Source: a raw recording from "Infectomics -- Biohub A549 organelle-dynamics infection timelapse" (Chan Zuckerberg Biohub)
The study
Live A549 human lung adenocarcinoma cells carrying fluorescent reporters were filmed in 3D on Mantis, a correlative label-free and light-sheet microscope, in three conditions: uninfected, dengue virus (MOI 5) and Zika virus (MOI 5), with 81 fields per condition.

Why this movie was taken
It is one of many fields from the uninfected control well, B2, to which no virus or vehicle was added. It was not chosen for what it shows and may be uneventful. Left panel: fluorescence, green = CAAX-mScarlet (plasma membrane), magenta = H2B-IFP (nucleus). Right panel: label-free phase of the same field, one plane. No channel reports infection. 0.260 µm per pixel; 11 frames, 120 min apart, from 5 h to 25 h after the other wells were infected (taking the archive's 'hours post perturbation' as the first frame). The fluorescence is a projection that may not span the cells' whole depth, shown at gamma 0.7 with fixed contrast; the brightest parts can saturate. Bleaching, drift and focus were not corrected. Fields of one well can overlap, so they are not independent replicates.

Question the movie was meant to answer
How do the shape, arrangement, membrane and nuclei of uninfected cells look over this period, as a reference for the infected wells?

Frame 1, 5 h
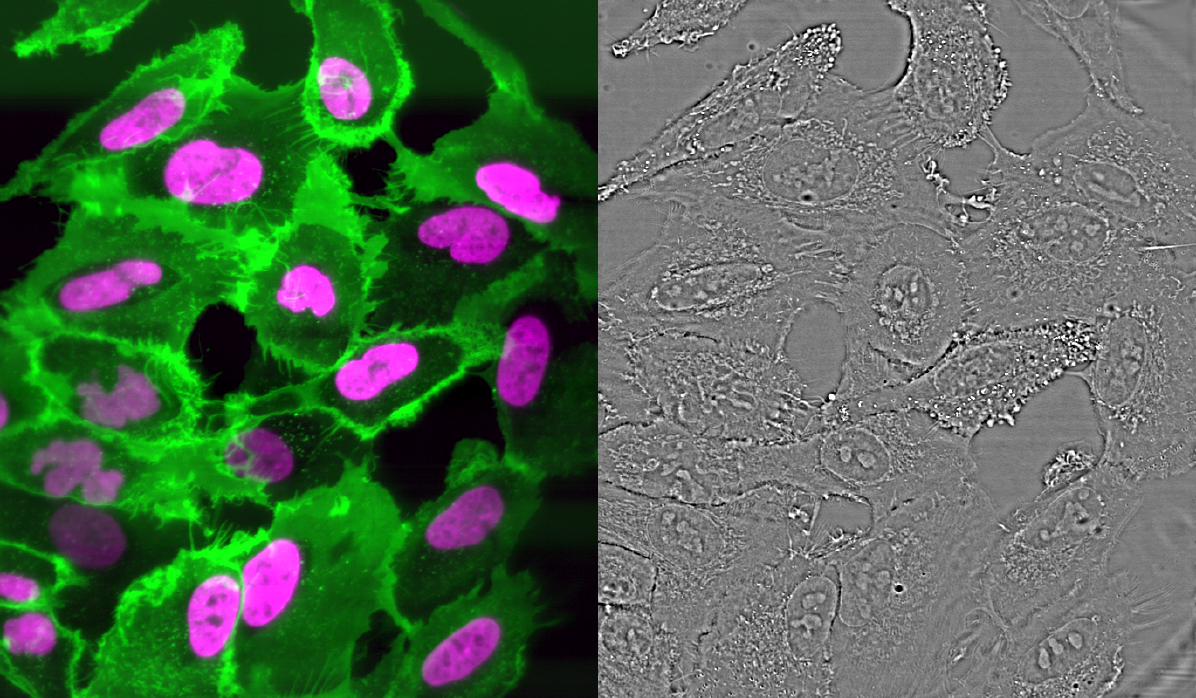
These are A549 cells, a lung adenocarcinoma line that keeps some alveolar type II character and grows as a loosely joined, motile epithelial sheet. CAAX-mScarlet carries a lipid tail that anchors it to the inner face of the plasma membrane, so it reports cell edges, protrusions and overlaps. H2B-IFP is built into nucleosomes and reports chromatin, nuclear shape and mitosis. With no virus added, the series asks what growth, migration and division alone do to these features. That matters because dengue and Zika can remodel membranes and deform nuclei in infected cells.

At 5 h the cells are spread and attached in a subconfluent layer, with bare substrate between some of them. Fine CAAX-rich spikes fringe many borders, probably a mix of filopodia and retraction fibres, and sheet-like margins overlap neighbours. Small CAAX puncta inside several cells are probably endosomes. Every clearly visible nucleus looks interphase, with nucleoli and perinuclear granules resolved in phase and no condensed mitotic plate. Several nuclei are already notched, and two at the left are deeply lobed, so irregular nuclei here need no infection. H2B level varies between cells, probably reflecting reporter expression and nuclear depth. One spindle-shaped central cell has a refractile, granular margin and may be partly retracted.

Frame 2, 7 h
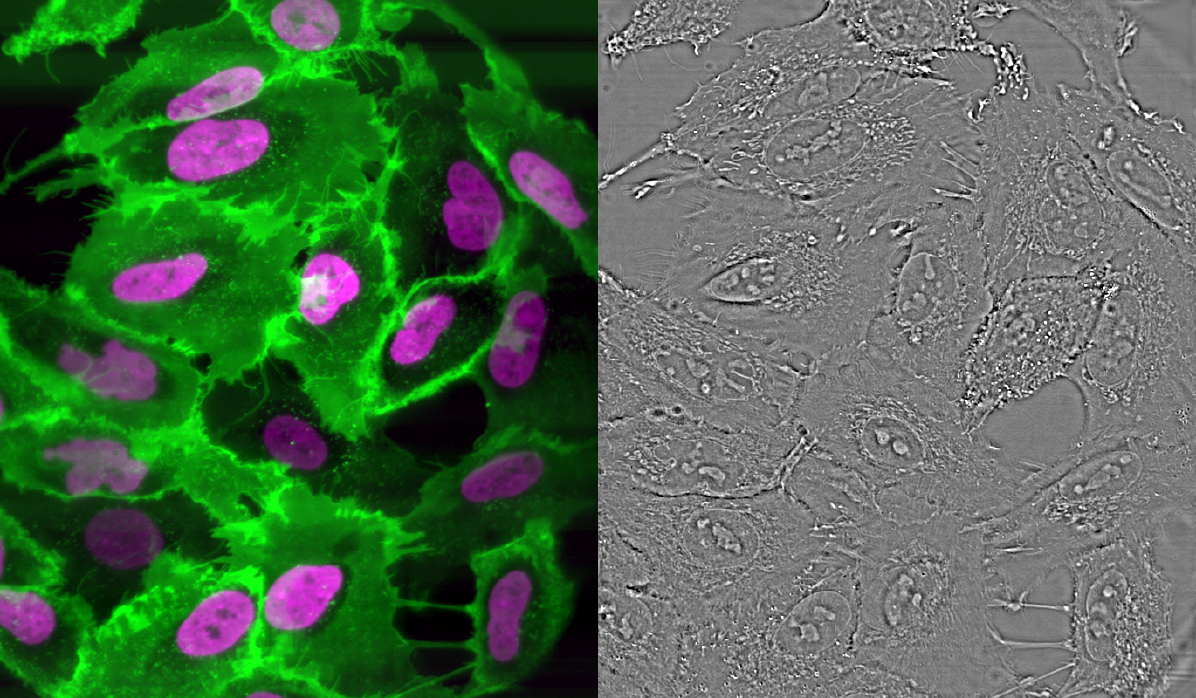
The sheet is rearranging by migration rather than division: neighbouring nuclei move in different directions, some by about 13 to 20 µm in 2 h, which uniform stage drift cannot explain, and no mitotic figure is visible. Near the centre, cells have spread over most of the bare patch, probably by actin-driven lamellipodia. At lower right, a cell has pulled away from its neighbours, opening a new gap spanned by CAAX-positive strands that also show in phase. These are probably retraction fibres or tethers held by residual adhesions.

The spindle-shaped cell has withdrawn its long tail and become compact, supporting the earlier suggestion of retraction. CAAX patches over several nuclei probably mark neighbours' margins or ruffles lying above or below them.

Nuclear shape varies in its stability. Two upper-left nuclei lost their notch or constriction, perhaps as cytoskeletal load changed. The right-hand notched nucleus turned but kept its cleft. The two deeply lobed nuclei remain irregular, and the lower one now ends in a small, bead-like H2B body about 3 µm across, probably a nuclear bleb or an adjacent micronucleus.

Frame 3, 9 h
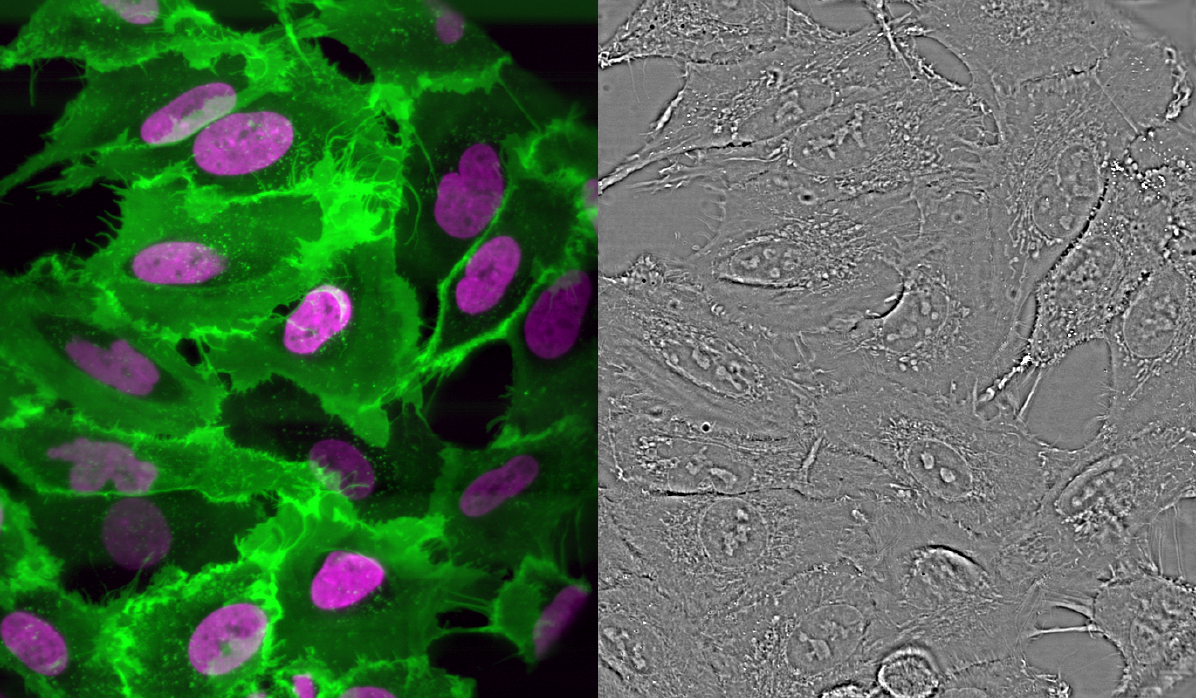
The sheet is still rearranging by individual cell migration. The formerly spindle-shaped cell has moved its nucleus about 22 µm up and right, squeezing between neighbours and drawing its rear into a tapered tail. Its compact stage at 7 h was therefore part of a crawling cycle, not lasting rounding. The central cell has spread a broad, fringed lamella into much of the vacated area, while the gap below the tail persists. The lower-right cell has pulled farther away, with only a few strands still bridging its gap, probably as adhesions release.

The upper of the two deeply lobed nuclei is now smoother, with one main cleft, while the lower stays irregular. Lobing can thus partly reverse here, probably through changing cytoskeletal load.

At the bottom edge, phase shows a newly rounded, refractile cell whose H2B forms a dense, solid block about 6 µm wide in its middle. This favours a metaphase plate seen edge-on, so the cell is probably in mitosis. Because the field edge cuts through it, a dying, detaching cell is not excluded.

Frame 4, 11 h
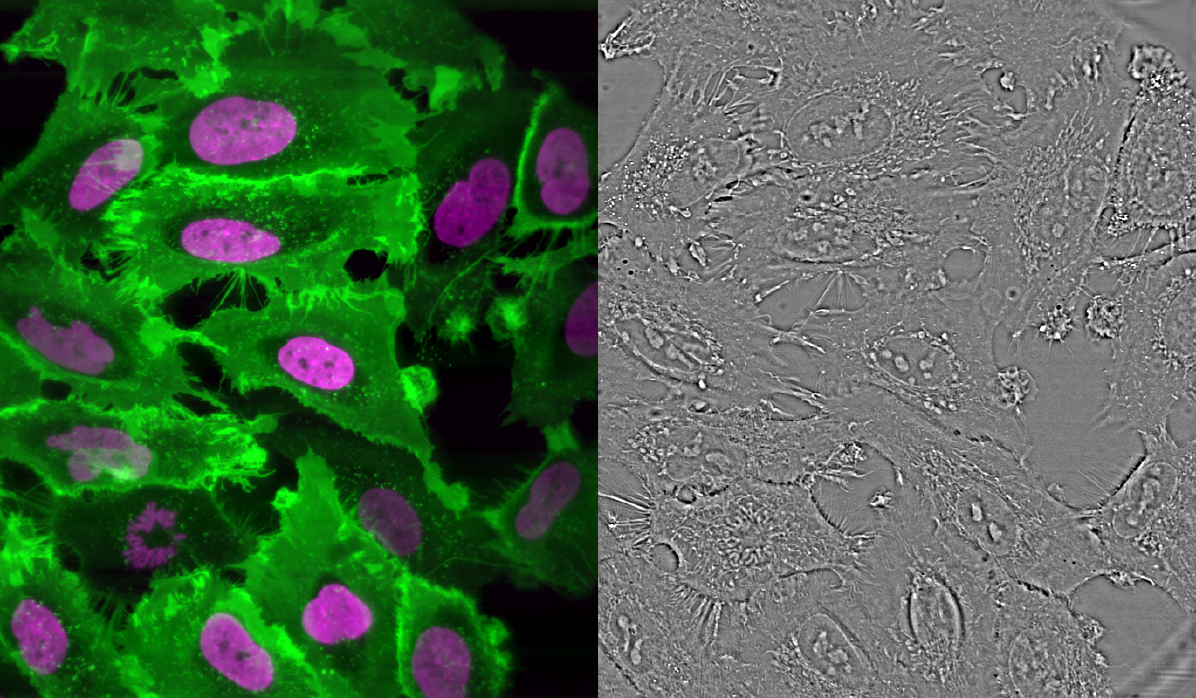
The sheet shows its first clear mitosis. The lower-left cell whose round interphase nucleus still had nucleoli at 9 h now carries its H2B in a ring with outward-pointing arms, and phase resolves worm-like chromosomes. This fits a prometaphase rosette, in which chromosomes probably surround the forming spindle, viewed end-on. The cell remains broad and anchored by marginal fibres, so its rounding is incomplete and flatness here does not rule out division.

Migration continues to loosen contacts. The formerly spindle-shaped cell appears to have carried its nucleus about 33 µm further upward, and its long tail is gone. Rounded, CAAX-rich granular bodies, roughly 10 µm across, now lie along the widened gap, probably retracted margins or shed membrane. The central cell's nucleus moved down about 11 µm, while new gaps opened above it, one spanned by a fan of probable retraction fibres.

The compact cell at the bottom edge is no longer visible; whether it divided, detached or left the field is unresolved.

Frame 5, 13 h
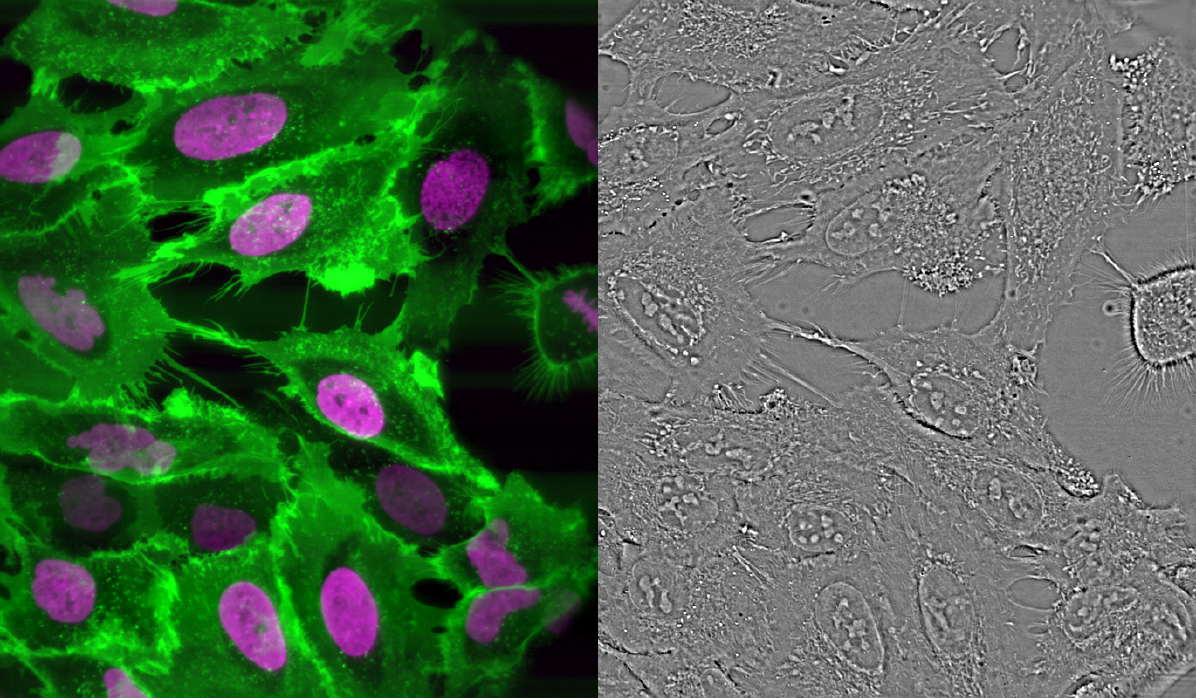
Three cells are now at successive stages of division. The lower-left cell has finished: where the prometaphase rosette lay, two nuclei of similarly dim H2B sit about 35 µm apart, each smooth-edged with nucleoli in phase. They are most likely its daughters, which have decondensed their chromatin and spread again within 2 h, although anaphase and cytokinesis fell between frames.

A second cell, at the right edge, is in mitosis. It has rounded up strongly, while radiating CAAX-positive retraction fibres keep it tethered. Its H2B forms a bar about 5.5 µm thick with chromosome arms projecting from it, a metaphase or late-prometaphase plate partly cut off by the field edge. Above and to its left, the right-hand notched nucleus has probably entered prophase: its H2B has broken into fine granules and threads throughout, and its nucleoli no longer show in phase, while the cell is still flat.

Contacts keep loosening: the central cell's nucleus moved about 14 µm down and right as its body narrowed, leaving a drawn-out tail. The cell above pulled back, gathering CAAX-rich, granular membrane at its margin, probably ruffled or retracting. At lower right, two closely placed nuclei are strongly indented, again without virus.

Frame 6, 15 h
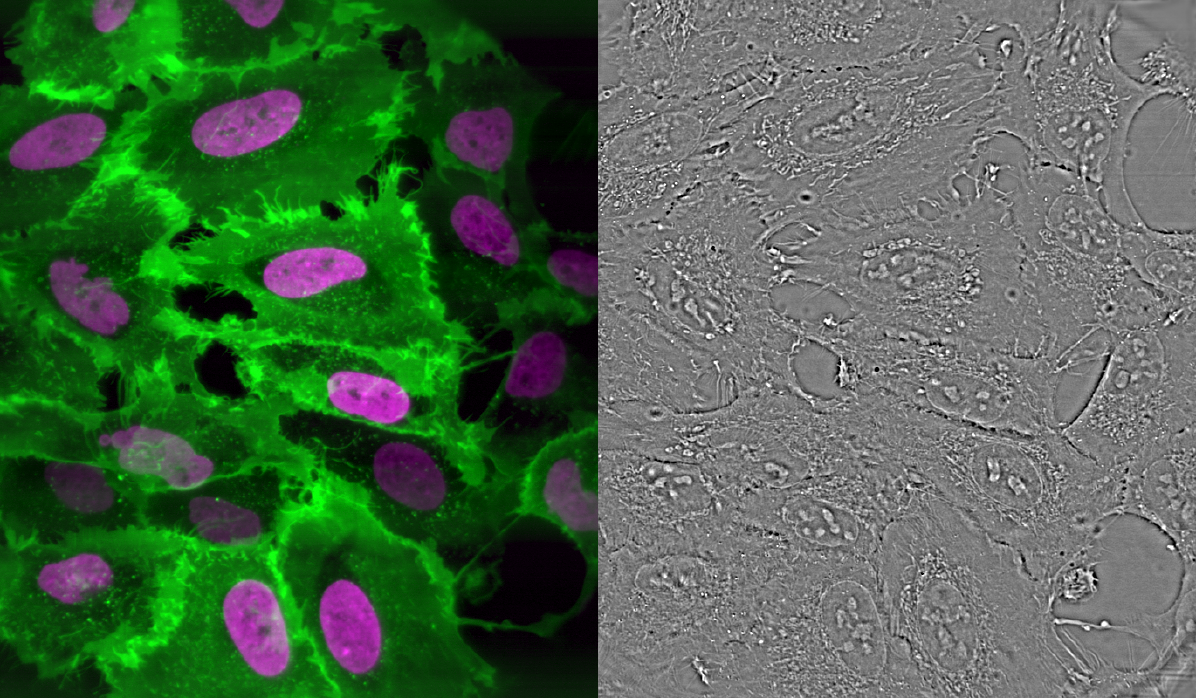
The sheet is re-closing its central gap while divisions add cells on the right. The cell above the gap moved its nucleus about 16 µm down and right and spread over most of the bare area, leaving small holes. Its bright CAAX clump is gone, so that membrane was probably a transient ruffle or retraction fold, reabsorbed as the cell flattened.

The rounded right-edge cell is no longer visible; two flattened interphase nuclei about 27 µm apart now flank its position, probably its daughters. Farther up, the cell that was in probable prophase at 13 h has most likely divided too. Two smooth nuclei with nucleoli and nearly equal H2B now lie about 24 µm apart where its single nucleus was, although a neighbour migrating in is not wholly excluded.

At lower right, the indented-nucleus cells have shifted away, opening a gap with tethers and a granular remnant. The lower lobed nucleus at left keeps its H2B bead, now clearly a ring with a dim centre, and its deep cleft has largely smoothed out. It is still irregular, again without virus.

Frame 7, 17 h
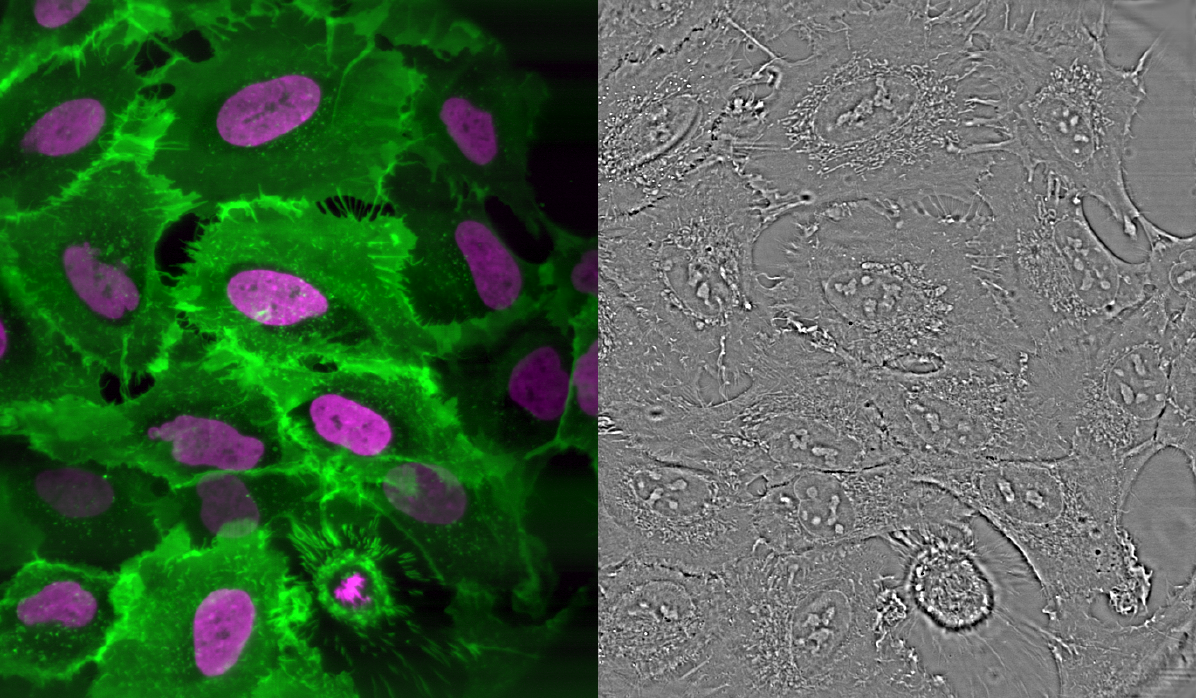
Another cell has entered mitosis, while migration nearly closes the central gap. The right-hand of the two bottom cells, flat with visible nucleoli at 15 h, is now a refractile sphere. Its H2B is compacted into a bright, irregular clump with protruding arms, fitting prometaphase or a not yet fully aligned metaphase. As it rounded, probably by disassembling focal adhesions and raising cortical actomyosin tension, it left a halo of radial CAAX-positive retraction fibres across its former footprint. In other cells, focal-adhesion disassembly at mitotic entry permits this rounding, and small integrin adhesions on the fibres help position the spindle (PMC9106588). Bare substrate now surrounds it, so division itself opens temporary gaps here.

Above, the cell that spread across the gap at 15 h now occupies the centre of the field. Its nucleus moved about 12 µm down and left, and spreading margins covered most of the bare area, though a gap persists at that cell's left edge. The former central cell lies just below it and moved about 9 µm.

The lower lobed nucleus moved about 13 µm to the right with its H2B bead still at its rear. Their travelling together favours an attached bleb, or a micronucleus in the same cell, over a neighbour's debris.

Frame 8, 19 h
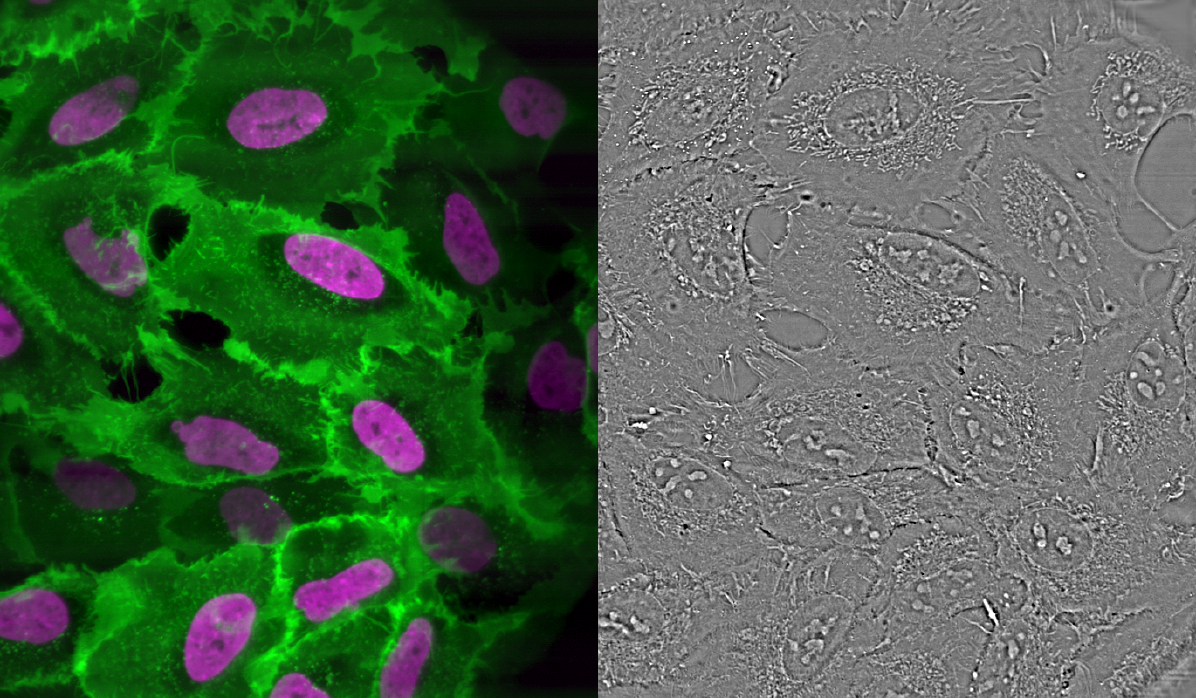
The bottom cell's mitosis has most likely finished, and its daughters have rejoined the sheet. The refractile sphere and its halo of retraction fibres are gone. Two flat, elongated nuclei about 25 µm apart now occupy the site, with nucleoli visible in phase and a CAAX-rich border between them. Anaphase and cytokinesis fell between frames, and a third nucleus entering at the bottom edge leaves some doubt about which two are sisters. The upper likely daughter's nucleus is notched at one end, perhaps from incomplete rounding after reassembly or from crowding. Spreading cells have covered the bare substrate left by rounding and most of the lower-right gap.

Elsewhere migration is opening space: the central cell's nucleus moved about 18 µm up and right, and new holes lie behind it, one crossed by probable retraction fibres. Beside them, the upper lobed nucleus has a wider cleft again. The lower lobed nucleus moved only slightly and still carries its bead, which remains ring-like in H2B, strengthening the case for a persistent bleb or micronucleus.

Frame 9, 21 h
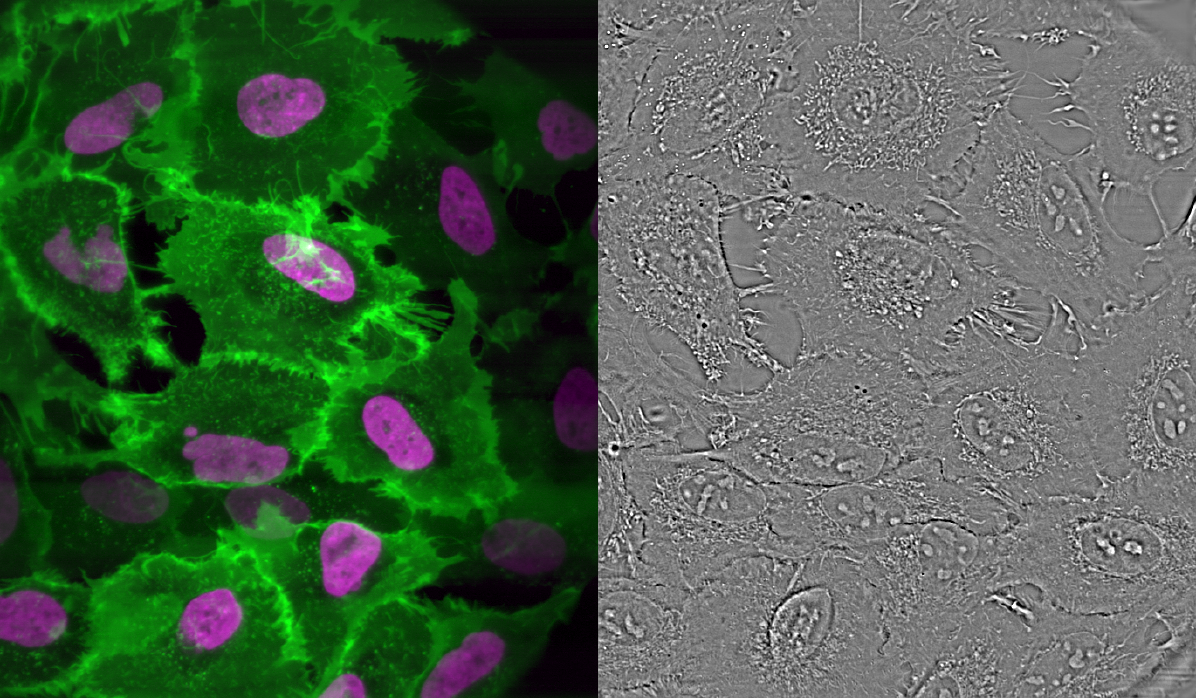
The sheet is loosening around the central cell, and no mitotic figure is visible. That cell's nucleus moved back left by about 6 µm. Its right margin now trails parallel CAAX-positive fibres into a new gap, also visible in phase, so it has probably retracted there. On its left, the small holes have enlarged. The neighbouring cell faces them with a smooth, inward-curved edge held by a few tethers, which suggests contractile tension between remaining adhesions. CAAX-rich folds now overlie the central nucleus and are probably dorsal ruffles or a neighbour's overlapping margin.

The lower lobed nucleus's H2B bead has changed. The dim-centred ring is now a compact body, with H2B peaking about 1.6 times the nuclear level, and it lies clear of the main body. This leans toward a micronucleus, because blebs in other cells carry less DNA than the nucleus (PMC11883270), though a bleb on an unresolved thin neck remains possible.

The upper likely daughter of the bottom cell's mitosis has lost its elongated, notched nuclear shape and become compact and roughly triangular, while its presumed sister lies farther away, about 42 µm. The notch was thus reversible, more consistent with mechanical load than a fixed defect. The upper lobed nucleus, in the cell beside the left gap, keeps a deep cleft.

